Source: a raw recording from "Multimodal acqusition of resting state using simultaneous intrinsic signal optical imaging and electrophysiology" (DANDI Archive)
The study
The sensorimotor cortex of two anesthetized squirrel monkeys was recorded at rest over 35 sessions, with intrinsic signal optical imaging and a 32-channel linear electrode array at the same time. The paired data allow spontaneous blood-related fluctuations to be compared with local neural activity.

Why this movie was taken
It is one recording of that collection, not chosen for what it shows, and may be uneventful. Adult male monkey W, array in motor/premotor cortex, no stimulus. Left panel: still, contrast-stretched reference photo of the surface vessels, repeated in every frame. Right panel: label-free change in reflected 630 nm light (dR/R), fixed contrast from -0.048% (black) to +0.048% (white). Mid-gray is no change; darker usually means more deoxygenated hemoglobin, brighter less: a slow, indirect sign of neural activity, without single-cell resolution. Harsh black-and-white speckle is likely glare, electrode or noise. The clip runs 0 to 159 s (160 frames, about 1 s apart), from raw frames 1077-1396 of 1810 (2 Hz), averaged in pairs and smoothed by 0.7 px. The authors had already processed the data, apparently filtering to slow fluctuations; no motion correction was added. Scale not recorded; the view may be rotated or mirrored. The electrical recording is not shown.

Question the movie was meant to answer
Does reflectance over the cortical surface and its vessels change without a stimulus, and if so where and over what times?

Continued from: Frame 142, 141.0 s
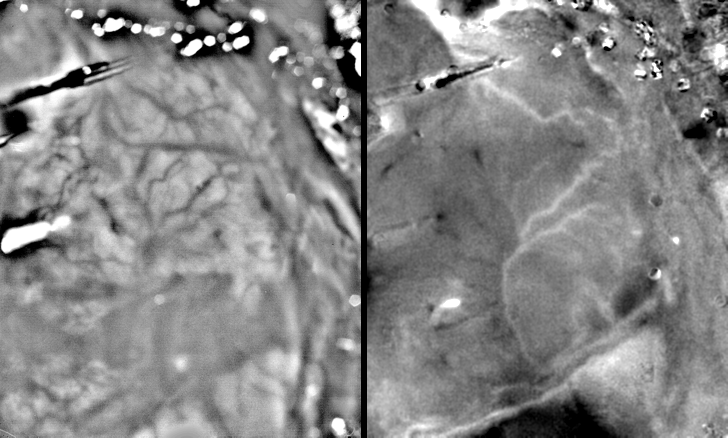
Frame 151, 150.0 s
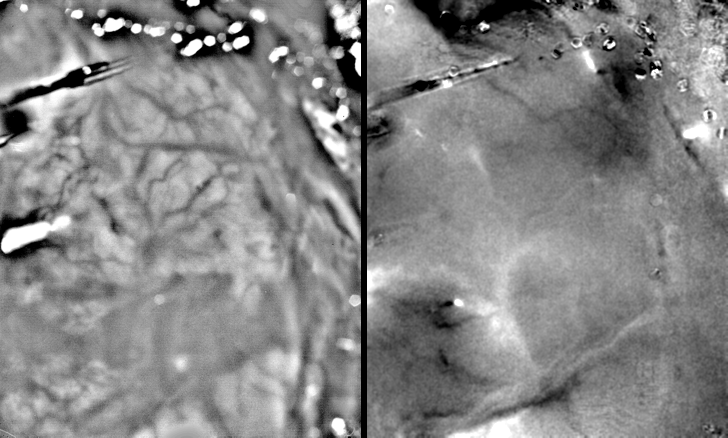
A new dark phase is starting at the shared junction of the arch and the tree near the craniotomy margin, while the pale phase drains away from that end. Pallor was lost along the arch and at the junction by 144 s, but lingered in the tree toward the bend until about 148 s. Cortex around the junction then darkened from 146 s and deepened through 150 s, as a thin dark line extended along the arch toward the electrode tip. This margin-first order repeats 45-50 s and favors pial arteries dilating from a common supply, so the venous reading of 141 s loses ground for the arch. The diffuse darkening could be filling small vessels or local deoxygenation; the blackest part, beside a white streak at the margin, may be motion.

The fine-branch territory darkened independently from 144-146 s, again against a sharp pale border like that at 105 s, supporting a stable vascular domain. Shaft-side tissue paled meanwhile, so the beds remain out of step.

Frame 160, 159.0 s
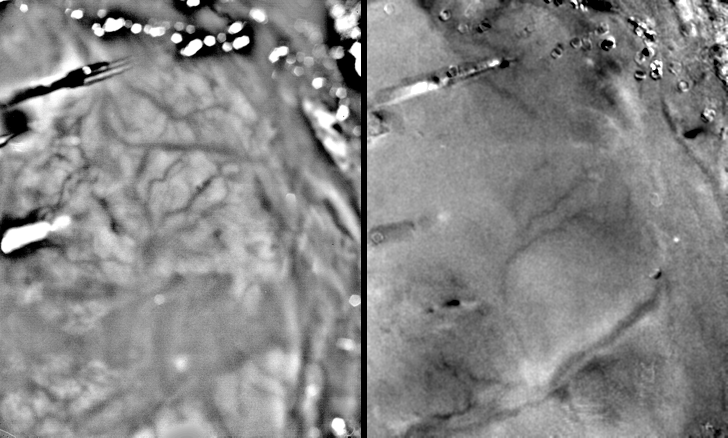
The presumed arteries have carried their dark phase outward from the craniotomy margin, and a separate vessel now appears to be draining the bed beyond them. The arch, dark since about 150 s, was followed by the tree's kinked line, which sharpened toward the bend by 153-155 s, as expected from dilation spreading along branches with a shared supply. The arch was already fading near the margin by then. The diffuse darkening at the junction faded meanwhile, and pale lines appeared there by 156 s, while the tree stayed dark.

The curved branch then darkened beside the tree from 154-156 s, growing out of darkening tissue. By 159 s it converges with the tree's line near the bend and continues faintly along the trunk that was dark at 119 s. The delay after the tree, and its darkening together with its bed, support a vein running beside an artery.

The rounded bed it borders stayed pale, and the fine-branch territory partly recovered. Spontaneous changes here are therefore shared along connected vessels and local in the tissue, recurring irregularly over seconds to tens of seconds. Their neural contribution remains unknown. The lower vessel's stark paired edges and the shaft's reversal may include motion.

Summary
Cortical oxygenation depends on the balance between arterial supply, local oxygen use and venous drainage; smooth muscle sets arteriolar tone. In this anesthetized cortex that balance never settled. Two neighboring vessel systems behaved differently. A kinked tree and an arch that converge near the craniotomy margin changed closely together: pale near 4, 33, 88 and 138 s, dark near 25, 48, 80 and 112 s, at irregular intervals. Several changes began at the margin (3, 45 and 144-150 s), others did not (28, 65-70 s). They are probably pial arteries that share a supply and show irregular vasomotion, as surface arteries do in anesthetized rat cortex (PMC12715225). A curved branch and trunk beside them darkened with their bed instead (0, 17-20, 67-69 and 119 s), the last time about 6 s after the presumed arteries and together with a border vessel; these are probably veins. Pale arteries and dark tissue often coincided, but either could come first (vessel at 86-96 s, tissue at 121-127 s). Vessel identity rests on timing and shape, since the movie shows neither flow direction nor diameter.

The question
Partly answered. Reflectance clearly changes without a stimulus, both along vessels and in the tissue between them, over a few seconds to roughly 10-20 s, without one stable period. Changes are shared along connected vessels (pale arch and tree at 36 s, dark network at 119 s), while tissue territories differ (dark wedge at 36 s; pale domain with dark borders at 77 s; pale rounded bed at 159 s). Two limits come from processing: almost nothing faster than about 0.12 Hz remains, so these timescales lie within a filtered band, and the average over the view is nearly constant, as if the shared signal had been removed. That hides body-wide changes and makes neighboring beds look more opposed than they may be (PMC4923135). The movie cannot show whether neurons drive any of this. Motion or focus probably contributes to the lower vessel's paired edges, the shaft's reversals and perhaps the general vessel pallor at 138 s.

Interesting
1. Tissue sometimes darkened before its surface vessels changed (60-70 s, 105-110 s, 121-127 s), but the order was reversed at 86-96 s. Local oxygen use, unseen arterioles or venous drainage could lead. I am moderately sure of the orders and unsure of the cause. Compare the simultaneous electrode recording with tissue near its tip, and add an isosbestic wavelength to separate blood volume from oxygenation.

2. Sharp borders returned in the same places with contrast reversed (shaft-side border at 41 and 54-57 s; fine-branch border at 105 and 146-150 s). They may separate stable supply or drainage domains. I am fairly sure they recur, less sure what they are. Test with correlation maps across the 35 sessions, made from motion-corrected raw data that keep the shared signal, and fluorescein angiography.

3. A presumed artery and vein run side by side yet darken separately (tree without curved branch at 80 s, curved branch after tree at 154-159 s), although at 138 s nearly all vessels paled together. Confidence that they are two vessels is high; that one is an artery and the other a vein, moderate. Laser speckle flow imaging or two-photon imaging of vessel diameter and flow direction would identify each vessel.

